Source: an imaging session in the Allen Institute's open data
# Slow to change image, quick to stop: calcium in the inhibitory neurons of visual cortex in a mouse in training

When one picture replaced another, the inhibitory neurons in this mouse's primary visual cortex responded at once, but their calcium took seconds to show it fully. It climbed or sank toward a new pattern one flash at a time, probably because calcium lingers in the cell body. The mouse had usually answered within 0.6 s, while the old pattern was still the stronger one. Yet the same cells' calcium could move fast. When the mouse halted to drink, almost all of them dimmed together, and they recovered as it ran on.

The calcium in these interneurons therefore carried two signals: a slow one that differed from cell to cell and said which image had been on the screen, and a fast, shared one that followed the body. Depth changed the mixture. Cells near the surface favoured what was new, and a quarter of them started strongly and faded over minutes, while the deepest cells followed each flash and each stop most strongly.

## The circuit and the task

Cortical inhibition comes from several families of neurons. Parvalbumin cells restrain the cell bodies of pyramidal neurons, and somatostatin cells restrain their dendrites. VIP cells mainly inhibit other interneurons. Layer 1, just under the surface, has its own interneurons, which sit among long-range inputs and inhibit the tips of pyramidal dendrites. In this mouse, a female nearly four months old, all these families were targeted with the calcium indicator jGCaMP8s. No cell's family is known, so every assignment below is a guess.

The recording followed 440 interneurons for an hour, about 9.5 times a second, in a column 400 µm wide. They lay at eight depths from 40 to 314 µm, roughly from layer 1 to the bottom of layer 2/3. Signals are given as percent change from a cell's baseline fluorescence (ΔF/F), and differences between them as points.

The mouse was at the training stage in which eight natural photographs replace simple gratings. One image flashed for 250 ms every 750 ms, typically 13 times, and then changed. A prompt lick after a change earned water. For the first 18 minutes the mouse caught 56 of 74 changes (76%), while licking at about 10% of repeats. It then paused for five minutes, worked half-heartedly until minute 32, and caught only 2 of the last 130 changes. It ran for three quarters of the hour, typically at 40 cm/s.

The basic visual response was ordinary. Flashes excited 89% of the cells and suppressed 3%. The population began to rise about 50 ms after an image appeared and peaked near 290 ms.

## 1. Calcium builds toward each image's pattern over seconds

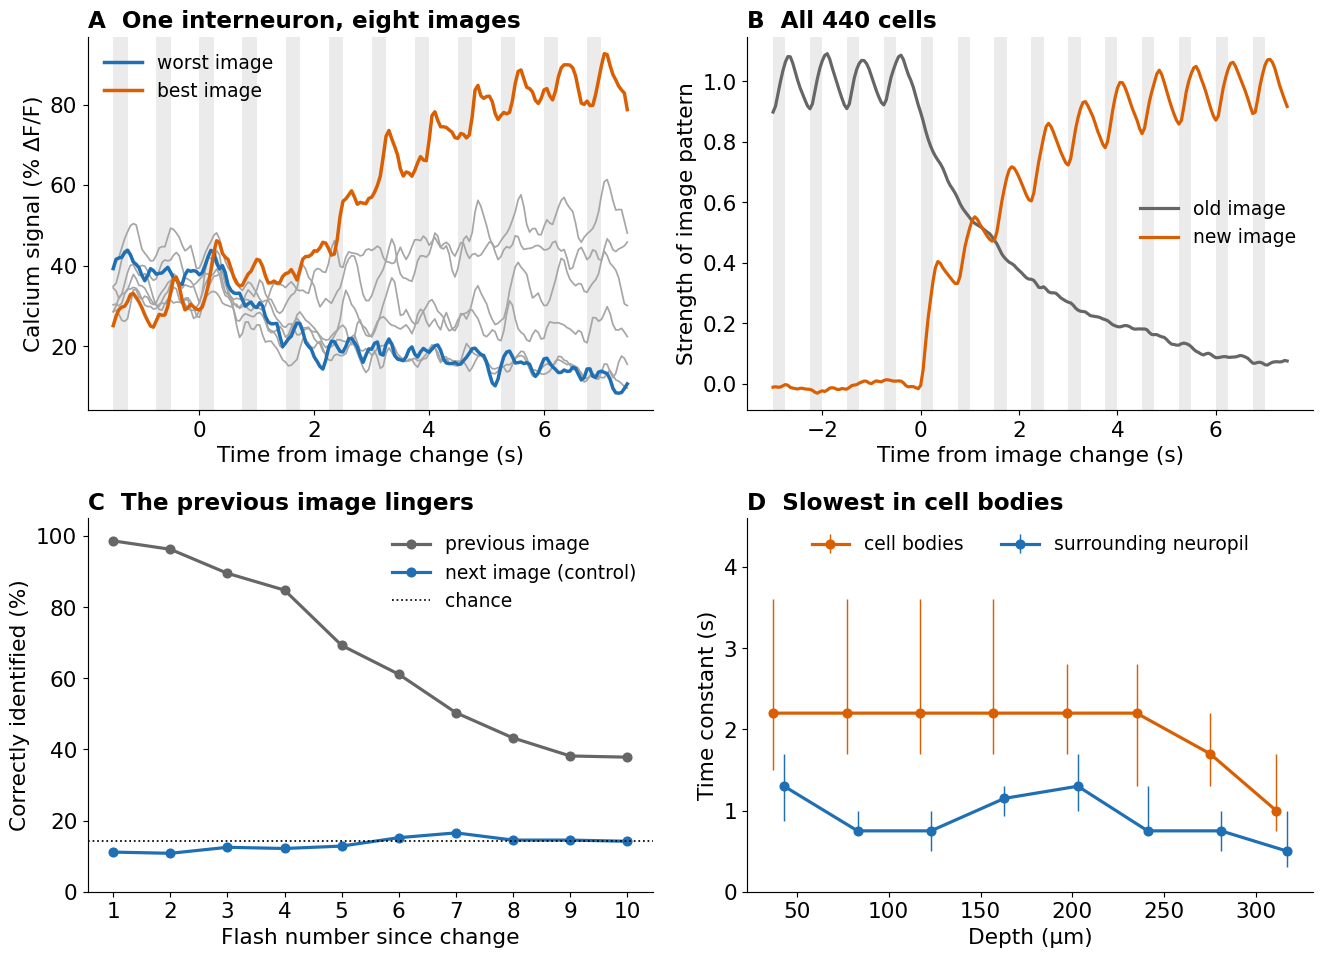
*Grey bands mark flashes. In B, 1 is the settled strength of an image's pattern across cells. D shows medians and the middle half of cells. Neuropil is the mesh of axons and dendrites around each cell body.*

Nearly every cell, 438 of 440, distinguished among the images. It did so mostly through a standing level that persisted across the grey gaps. A typical cell's level differed by 23 points between its best and worst image, about three times the 7-point ripple that each flash produced.

That level took time to form. A new image's pattern reached 29% of its settled strength during the first flash and gap, 63% during the third and 91% during the sixth. The old pattern drained away over the same period. During the first flash and gap, the population still looked like the old image after 97% of changes. Seven seconds after a change, the cells still revealed the previous image 38% of the time, against 14% by chance. They revealed nothing about the next image, so slow drift did not create this trace. The typical cell had a time constant of 2.2 s, which shortened to 1.0 s in the deepest plane.

A fading record of recent images is just what a change detector needs, and it is tempting to call this a memory. Much of the evidence points to something humbler: calcium accumulating in the cell body. The input switched at once, because the step added by the first flash identified the new image at least as well as later steps did (94% against about 80%). The old pattern lost its flash rhythm immediately and decayed smoothly, as a residue would. The surrounding neuropil, whose thin processes should clear calcium faster, had a time constant of only 1.0 s. Brighter cells, which may hold more calcium-binding indicator, were slower than dim ones (2.7 against 1.9 s), although neuropil light mixed into the dim cells explains part of that gap.

One result does not fit a simple sluggish cell body. The same cells followed running with a time constant of about 0.3 s. The indicator itself is also fast in other preparations (Zhang et al., 2023). My best guess is that somatic calcium here has a fast component and a long tail, and that the tail sums successive flashes. A slow change in firing may contribute, but only electrical recording could show that.

## 2. Stopping to drink lowers activity throughout the column

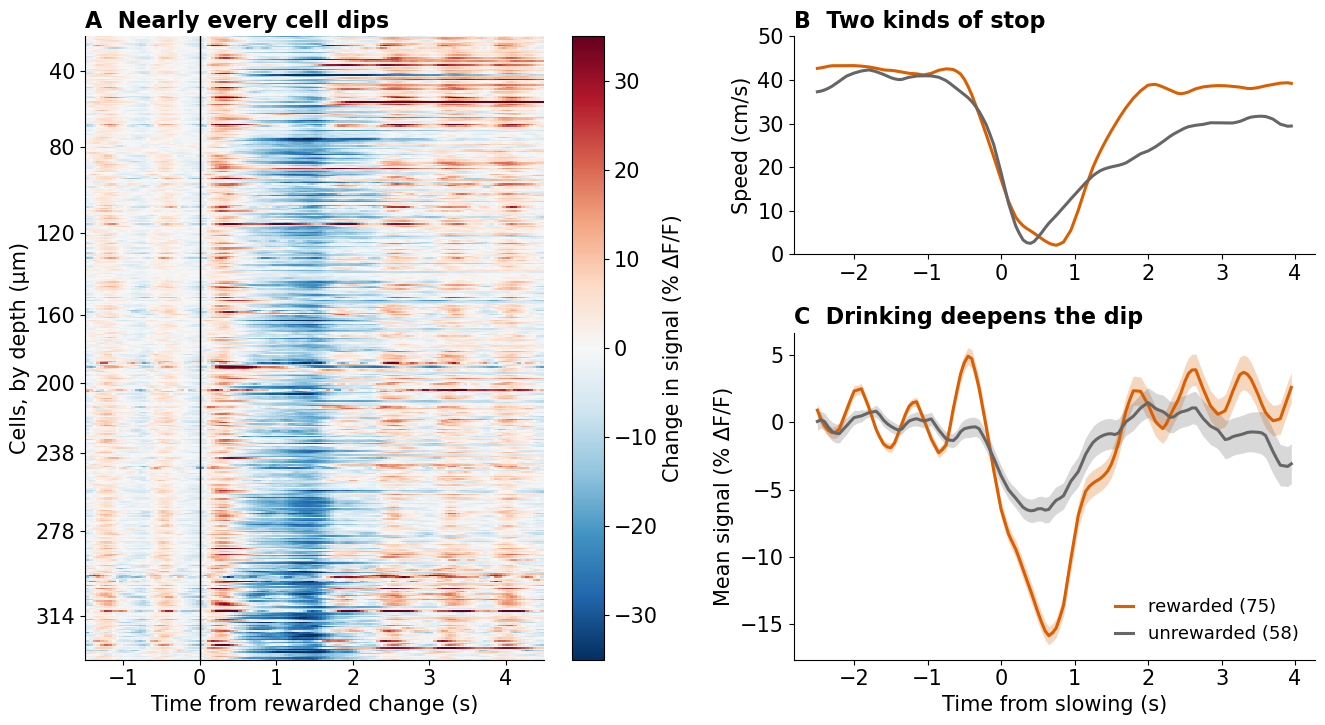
*A: each row is one cell, averaged over 79 detected changes. B and C: stops during the first 32 minutes.*

After a detected change, the interneurons gave a brief visual response and then fell together. Compared with missed changes that the mouse ran through, 85% of cells dropped and only two rose. The average fall was 13 points: 8 at 40 µm, about 10 through the middle planes and 20 at 314 µm. The population reached its low point 1.45 s after the change, at the same moment as running speed, which had fallen from 42 to 3 cm/s. Both had largely recovered a second later.

Slowing accounted for about half of this. Unrewarded stops from a similar speed, in the same part of the session, lowered the population by 6 points, against 13 for rewarded stops. The extra depth tracked licking, at about one point per lick, but licks and water came together too closely to be told apart. Neither stopping nor licking was always enough. Stops without licks lowered the population by 7 points after the mouse had given up, but by only about 1 in the first 18 minutes. Eleven bouts of licking that began while the mouse was already still brought no dip.

So widespread a dimming could be an artefact, and cells at the edge of the view suggest that the brain did shift sideways on these trials. But trials with no sign of a shift still dipped by 10 points. The neuropil also dimmed everywhere, which a small displacement should not cause. Its light did not simply account for the cells' dip, which survived in 69% of them, at about two thirds of its size, when the whole neuropil signal was subtracted. Vertical movement and partial eye closure remain possible contributors.

The likely mechanism is a brief withdrawal of the excitation that accompanies running, deepened when the animal turns to drinking. It need not mean that pyramidal cells are released from inhibition, since they may be losing the same drive.

Other work has found that reward activates most VIP interneurons across the cortex, with a slow time course in visual cortex (Szadai et al., 2022). No fast activation of that breadth appeared here. A smaller, late one did: two to four seconds after a rewarded change, 28% of the cells at 40 µm were elevated, against 8% of deeper cells, among which it was commonest at 314 µm. These may be the counterpart of that slow response, although the mouse was also resuming its run.

## 3. Running and image change seem to add separate amounts of drive

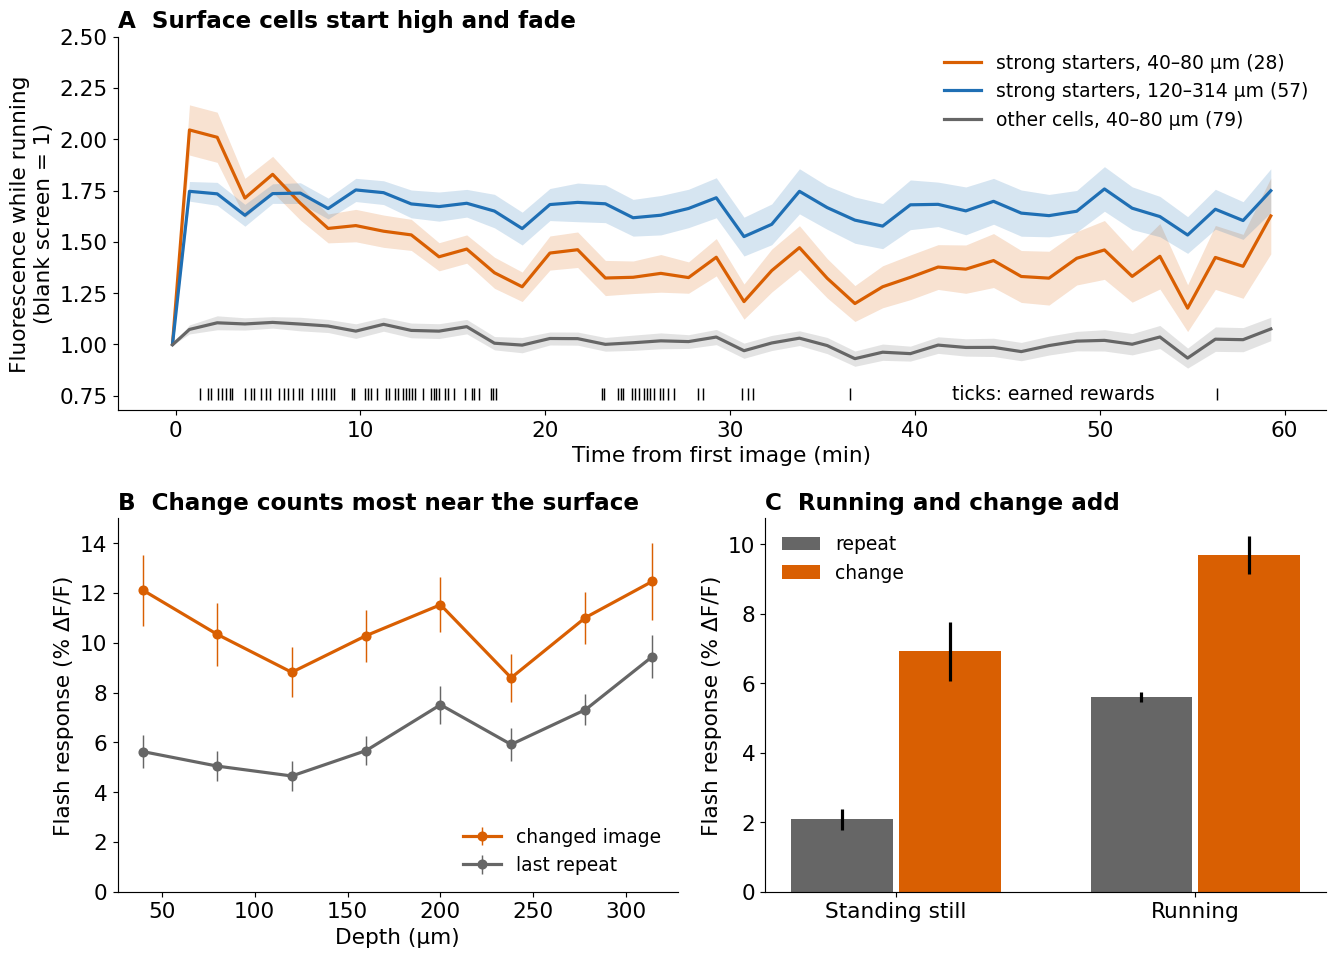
*A: "strong starters" brightened by more than 40% when the flashes began. B: responses while running. C: the last 28 minutes, when the mouse had stopped working. Bands and bars show standard errors.*

Across the hour, 85% of the cells were more active during running and only 2% were less active. The typical cell sat 12 points higher in a running mouse than in a still one. The share of cells raised by running was lowest in the top plane, at 64%, and reached 100% at 278 µm. This agrees with the finding that locomotion recruits parvalbumin, somatostatin and VIP cells alike during visual stimulation (Pakan et al., 2016).

Running also mattered greatly for the response to a repeated image (panel C). A repeat evoked 5.6 points during running but only 2.1 at rest. A changed image evoked 9.7 and 6.9. Change thus added four to five points in either state. Had running simply multiplied the visual input, that bonus would have more than doubled as well. Instead, change stood out most in the resting animal, where it tripled the response. The comparison rests on only 19 changes at rest and 36 during running.

The change response did not require the mouse to act. It persisted after the animal gave up, and during the working period it was only slightly larger for caught than for missed changes (11.8 against 10.4 points, a borderline difference). It probably reflects fresh input pathways that have not yet adapted, with running supplying a separate drive that keeps adapted inputs effective. Whatever made the mouse miss a change, the news had still reached these cells.

## 4. Surface cells favour the new, over seconds and over minutes

Overall, 61% of cells responded more to an image when it was a change than when it was a repeat, and under 2% responded less. This preference was graded with depth (panel B). A change evoked 2.2 times the repeat response at 40 µm, 1.8 times at 160 µm and 1.3 times at 314 µm. The deepest cells responded just as strongly to a change, but they went on responding to the repeats. They were also the cells with the fastest image signals, a combination that would suit parvalbumin cells close to the thalamic input layer.

A slower version of the same contrast unfolded over the session (panel A). When the flashes began, 28 of the 107 cells in the top two planes brightened sharply, doubling their fluorescence on average. They then faded with a time constant of about eight minutes. Around minute 20 they had typically lost 30% of their early fluorescence. Deeper cells that had also started strongly lost only 7%.

Bleaching or a change of focus is an unlikely cause, because the other cells in the same surface planes lost just 5%. Running is not the cause either, since all these values come from running periods. Nor did the fade simply follow effort. Most of it occurred while the mouse was still working well, and the return to work at minute 23 did not reverse it. The cells did partly rebound in the final minute, when the whole population brightened for no evident reason.

In auditory cortex, layer 1 interneurons marked by the gene NDNF come over days to respond less to sounds that have been repeated without predicting anything, and more to sounds that have gained meaning (Abs et al., 2018). The fading cells here may be their visual relatives, reporting either novelty or the arousal of a session's start. If so, inhibition of pyramidal dendrites in layer 1 is strongest in the first minutes of a training day and then relaxes.

In well-trained mice, VIP cells are suppressed by familiar images and ramp up between flashes, whereas novel images excite them (Garrett et al., 2020). Here 8% of cells ramped before the next flash, about half of them in the two deepest planes. VIP cells are a minority of interneurons, so this small share cannot say how familiar the images had become, and the mouse's earlier exposure to them is not known.

## 5. A few dozen interneurons identify the image

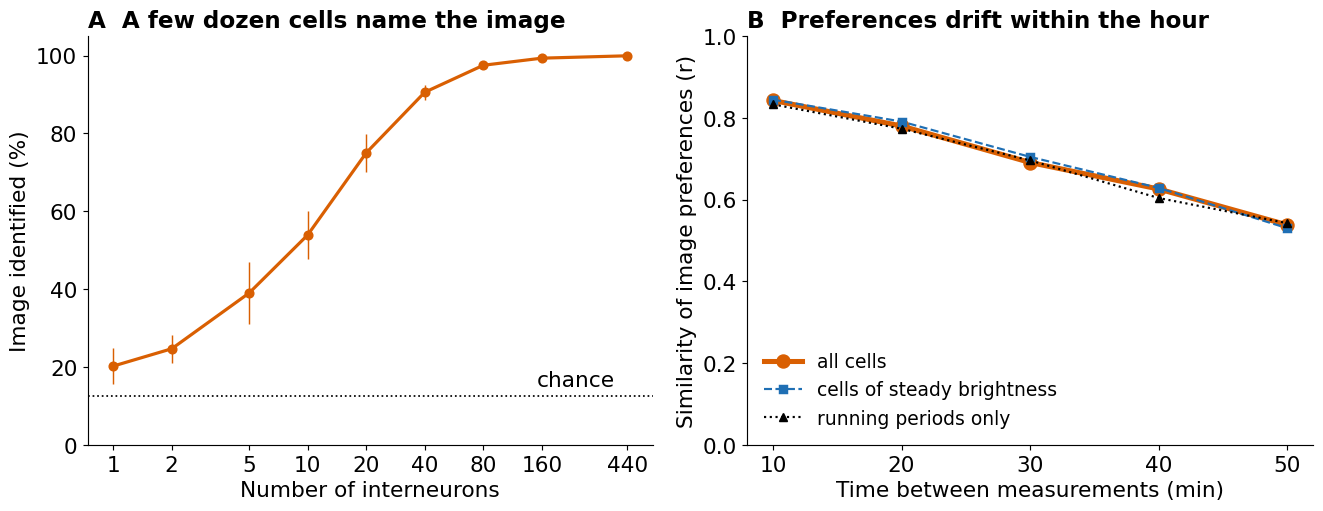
*A: randomly chosen cells, tested on a single flash and gap once the pattern had settled. B: the median correlation between a cell's preferences for the eight images in two ten-minute periods.*

Interneurons are often described as broadly tuned, but their differences added up quickly. Once the pattern had settled, one cell identified the image on 20% of held-out flashes, where chance is 12.5%. Ten cells reached 54%, twenty 75%, forty 91% and eighty 98%. Every depth did about equally well, including layer 1, with forty cells giving 89 to 94%. The mouse's own running and licking identified the image on only 14% of flashes, so they were not the source. Running speed was harder to read out: forty cells captured 55% of its variation, and all 440 captured 78%.

Preferences were unevenly shared. One photograph was the favourite of 39% of the cells, and another was the least effective for 32%. Yet near neighbours were barely more alike than cells 100 to 200 µm apart. The probable explanation is that all these cells view the same small part of each photograph, which sets a common bias, while each draws on its own sample of excitatory inputs.

## 6. Preferences drift steadily within the hour

A cell's image preferences correlated at 0.84 between neighbouring ten-minute periods, but at only 0.54 across fifty minutes. The decline was nearly linear. The favourite image stayed the same in 56% of cells between neighbouring periods, and in 38% between the first and last. Measurement noise would lower all these comparisons about equally, so the slope is a real change.

The tissue crept sideways during the hour, but the drift was just as large in the 177 cells whose brightness stayed steady (0.53 at fifty minutes), which argues against cells slipping out of view or focus. It was the same during running alone (0.54), and it continued after the mouse had quit. The whole population nevertheless kept its message. A readout of all the cells, fixed during the first 18 minutes, still named the image on 94% of flashes in the last 28. Small groups did not keep it so well: a fixed readout of forty cells fell from about 90% to 60%.

Synaptic change during learning is one possible cause, but it is not the one I would bet on first. The neuropil's preferences drifted too, which suggests a change in shared input. Changes in behavioural state are known to contribute to apparent drift in mouse visual cortex (Sadeh and Clopath, 2022). A slow shift in gaze or pupil size would alter what every cell receives from the same photograph, and no eye measurements were available to test this.

## 7. Without images, the cells may be more loosely tied together

The session held only 40 s without images, half before the task and half after, so this last finding is tentative. Pairs of cells correlated at 0.07 on average during those periods. In equally short stretches of the task, their fluctuations around the usual image responses correlated at 0.16. Shared responses to running and licking made up about half of that gap, since the task value fell to 0.11 without them.

Some structure carried over. Pairs that fluctuated together in the task tended to do so without images too, with a similarity of 0.31, where an equally short sample of the task gave 0.70. Cells that liked the same images were only faintly more likely to be active together on the blank screen (0.08, small but above chance). Common inputs that do not depend on the picture, such as those carrying arousal, could supply this lasting structure.

Before the first image, the mouse briefly slowed or stopped four times and the population did not follow. But stops without licking early in the task also had almost no effect, so this does not show that the cells need visual drive to follow movement.

## What this session suggests

In this one mouse, the inhibitory neurons of visual cortex carried both a common signal and a detailed one. Movement raised and lowered nearly all of them together. Beneath that, each cell's calcium settled at its own level for each image, precise enough for forty cells to name the picture. The clearest division of labour ran with depth: surface cells emphasised changes, and some of them the start of the session, while deep cells kept pace with the continuing stream of flashes. Whether that gradient reflects different interneuron families or different inputs, and whether the seconds-long image trace ever reaches the cells' output, are questions this recording leaves open.

